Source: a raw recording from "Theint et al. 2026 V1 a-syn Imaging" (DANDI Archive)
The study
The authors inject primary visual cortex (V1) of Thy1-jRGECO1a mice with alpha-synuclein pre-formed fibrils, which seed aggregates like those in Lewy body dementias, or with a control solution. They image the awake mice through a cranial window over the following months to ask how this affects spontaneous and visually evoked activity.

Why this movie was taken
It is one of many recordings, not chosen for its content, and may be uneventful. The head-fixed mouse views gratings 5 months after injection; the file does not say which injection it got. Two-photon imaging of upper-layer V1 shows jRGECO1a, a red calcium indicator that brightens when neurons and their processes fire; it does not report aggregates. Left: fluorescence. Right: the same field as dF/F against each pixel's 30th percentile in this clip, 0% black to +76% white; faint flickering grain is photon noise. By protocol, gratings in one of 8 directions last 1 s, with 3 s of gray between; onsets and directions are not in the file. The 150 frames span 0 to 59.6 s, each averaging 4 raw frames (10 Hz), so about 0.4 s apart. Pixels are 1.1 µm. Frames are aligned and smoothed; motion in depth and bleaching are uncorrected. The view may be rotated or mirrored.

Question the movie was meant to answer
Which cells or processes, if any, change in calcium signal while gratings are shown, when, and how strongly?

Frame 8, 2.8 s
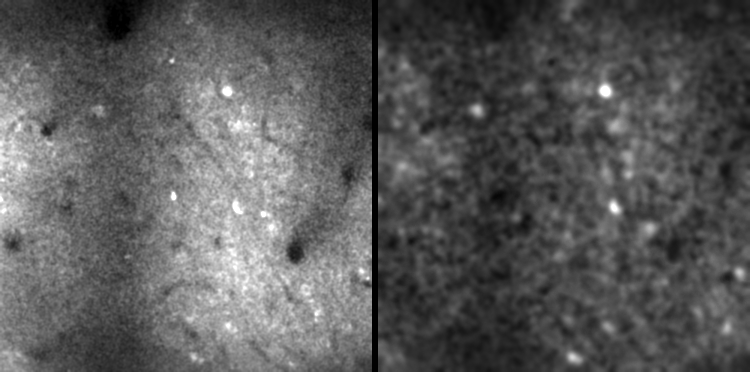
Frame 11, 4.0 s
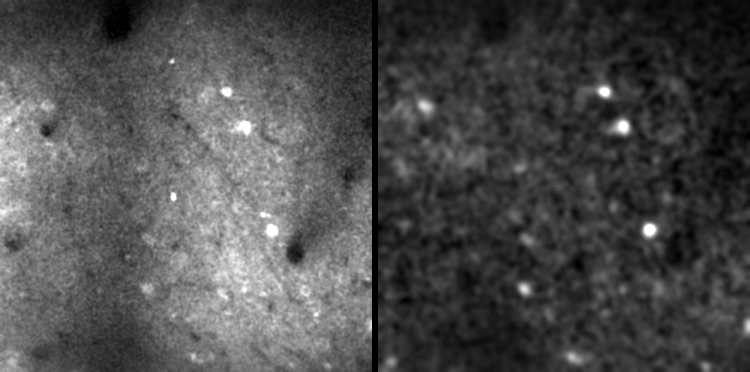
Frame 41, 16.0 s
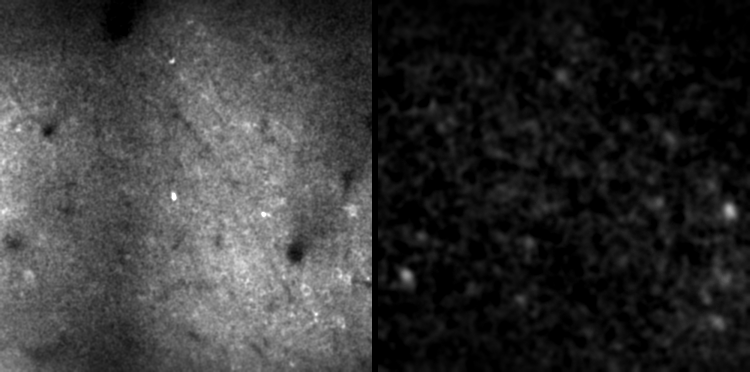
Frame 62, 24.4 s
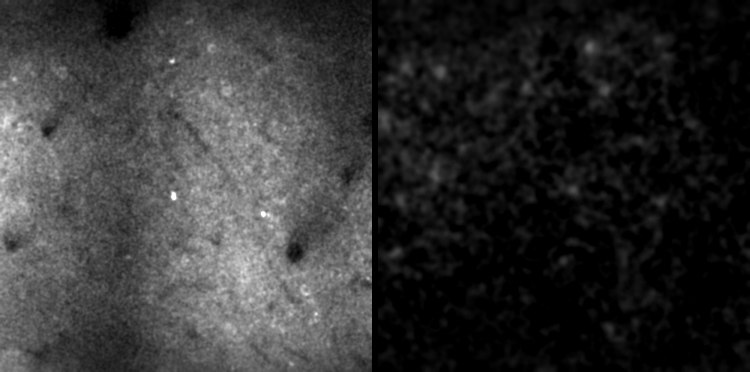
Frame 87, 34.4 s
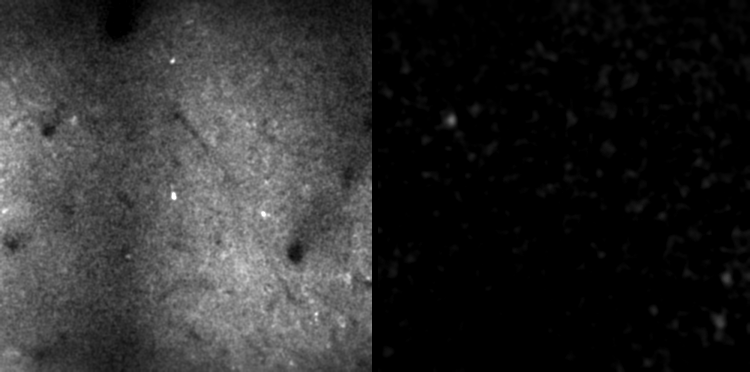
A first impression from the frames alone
Population pattern returns every fourth 4-s cycle, suggesting orientation rather than direction dominates. The upper neuron returns near 2.8, 19.2, 34.8 and 50.8 s, the upper-left one near 7.6, 23.6, 39.2 and 55.6 s, and the left-edge one at 10.8, 26.8, 42.8 and 58.8 s. Three different cells keep a 16-s period at different phases, which arousal alone would not easily give. If the 8 directions advance in 45-degree steps, 16 s separates opposite directions of one orientation, so these cells would show little direction preference. The recurrence is seen; the orientation reading is inference, because the stimulus order is not in the file.

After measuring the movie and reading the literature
Visual neurons repeat every fourth grating
In three of four one-minute recordings from awake mouse visual cortex, much the same cells light up on every fourth 4-second grating cycle, as expected if gratings rotate in fixed 45-degree steps and the cells respond more to a grating's orientation than to its drift direction, although the stimulus order itself was not recorded.

What could not be tested comes first: the stimulus order is absent from the files, so orientation tuning is inferred. One of four grating clips, from mouse 901, shows no recurrence.

The first reader saw three neurons in mouse visual cortex that each lit up every 16 s, at different phases. That is correct: all 11 expected responses inside the measurement window occur, and position in the four-cycle sequence explains 75 to 90% of each cell's variance. The cells also have smaller off-phase events, so the repeat is strong but not exclusive.

The pattern extends beyond these cells, though not to all: 12 of 100 spots repeat individually at p<.01, with 1 expected. Population patterns 4 or 12 cycles apart exceed the typical unlike pair in 12 of 12 cases. Phase can be decoded in 11 of 14 cycles with the 8-cycle repeat withheld (chance 4.3). Correlations are nevertheless small, 0.05 to 0.10. Brightness of the whole field does not favour 16 s, so it is the identity of the active cells that cycles.

Two of three other grating clips repeat it (899/219 and mouse 122), and neither of two spontaneous clips does. Identical averaging and cropping were applied to those, so processing did not create it.

In all three positive clips, patterns an odd number of cycles apart are more alike than patterns 2, 6 or 10 apart. Orientation-tuned cells predict this if gratings rotate in 45-degree steps, because the angle between orientations is then 45 rather than 90 degrees. A random order does not. Four stimuli cycling every 16 s would also fit, which the protocol's eight directions and mouse 122 argue against, but not decisively.

The claim of little direction preference is partly supported. In held-out cycles, opposite directions evoke nearly as much as preferred ones (12.6 against 9.9 and 10.4 against 10.2 in mouse 899; 6.3 against 5.1 in mouse 122), and more than the rest. Yet population patterns in mouse 122 distinguish same from opposite directions (0.252 against 0.110, p=0.025 uncorrected), and the intervals for 899 are wide. Orientation outweighs direction in three clips from two mice; the size of the direction component is open because each direction appears at most twice.

This is ordinary physiology. The nearest paper opened, PMC7092962, reports weak direction selectivity in superficial mouse V1; PMC4338011 reports stronger selectivity in awake mice. The source paper could not be opened. Nothing here bears on alpha-synuclein, since injections are unknown. What remains new is only practical: stimulus phase can be recovered from some unlabelled recordings.

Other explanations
1. Only four distinct stimuli cycling, so that 16 s is an identical repeat (about 12%). The two 899 clips fit this equally well, and the 45/90-degree test cannot exclude it. Against: the protocol states 8 directions; in mouse 122 repeats at 8 cycles beat 4 cycles (p=0.025, uncorrected), though its held-out comparison shows only a small difference (6.3 against 5.1).
2. Randomised directions with chance recurrence (under 1%). Against: p=0.0002 to 0.0006 in three clips plus the ordered structure. 901 alone would be compatible with a random order or with weak signal; this is unresolved.
3. Arousal, running or an intrinsic 16-s rhythm (about 1%). Against: different cells at different phases, no 16-s brightness component, absent in both spontaneous clips. Arousal may explain changing amplitudes and off-phase events; running and pupil are not available.
4. Motion, frame averaging, display or excerpting (under 1%). Averaging four 10-Hz frames gives 10 frames per 4-s cycle and cannot create cell-specific 40-frame recurrence; the spontaneous clips had the same processing and lack it. No duplicated frames (smallest difference 8.5), shifts at most 2 raw px. The field is a single plane, not a projection. Motion in depth is uncorrected. Excerpting (60 of 150 s) limits each direction to at most two presentations, so it weakens direction estimates rather than producing the pattern.
5. Learned sequence prediction (about 1%; not testable without omitted or reordered gratings).

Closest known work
PMC7092962 (nearest; passages read): mouse V1 by depth. Superficial layer 2/3 cells respond more to the null direction; direction index of the strongest responders 0.22 in superficial layer 2/3, 0.53 in layer 4. Same: orientation outweighs direction superficially. Differs: 16 directions, known stimuli, no fibril study. Left as new here: only that the stimulus cycle can be read from unlabelled recordings, which is a method remark and not new biology.
PMC4338011 (passages read): awake V1 direction index 0.61, against 0.45 under anaesthesia. This argues against assuming weak direction preference in awake mice.
PMC6181368 (passages read): Thy1-jRGECO1a mice, 8-direction gratings, tuned layer 2/3 cells. Same indicator; anaesthetised.
PMC6448874 (passages read): two-photon orientation tuning with randomised order, where fixed recurrence is not expected.
PMC8643497 (opened by keyword): alpha-synuclein seeding and cortical calcium imaging; keywords matched only its references.

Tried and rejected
- The first full-resolution analysis gave no output and its rerun was too slow and incomplete; redone at half resolution.
- Plain autocorrelation was significant at 16 s in 218 (p=0.016) and 122 (p=0.006) but not in 899/219 (p=0.24), where it was at 32 s (p=0.022). Stimulus-locked cycle vectors were then used. Spontaneous clips were negative either way.
- Onset was set from field brightness, not from recurrence. The opposite-pair contrast depends on it: 218 ranges from -0.01 to 0.24 over ten onset phases, 122 from 0.00 to 0.14, as expected for a stimulus-locked signal. Spontaneous clips never exceed 0.05, 901 never exceeds 0.06. Window lengths of 3 to 5 frames and 30, 60 or 100 spots keep the contrast positive in the three positive clips (0.06 to 0.36).
- Direction indices of cells chosen for a 4-cycle period (medians 0.23, 0.15; 0.34 in 122) favour orientation cells and were not used as evidence; held-out responses replaced them.
- The simulation's noise and tuned fraction were hand-chosen; it indicates scale only.
- Spots may include neurites or duplicates; cycle shuffles do not assume independent cells. P values are not corrected for multiple tests.

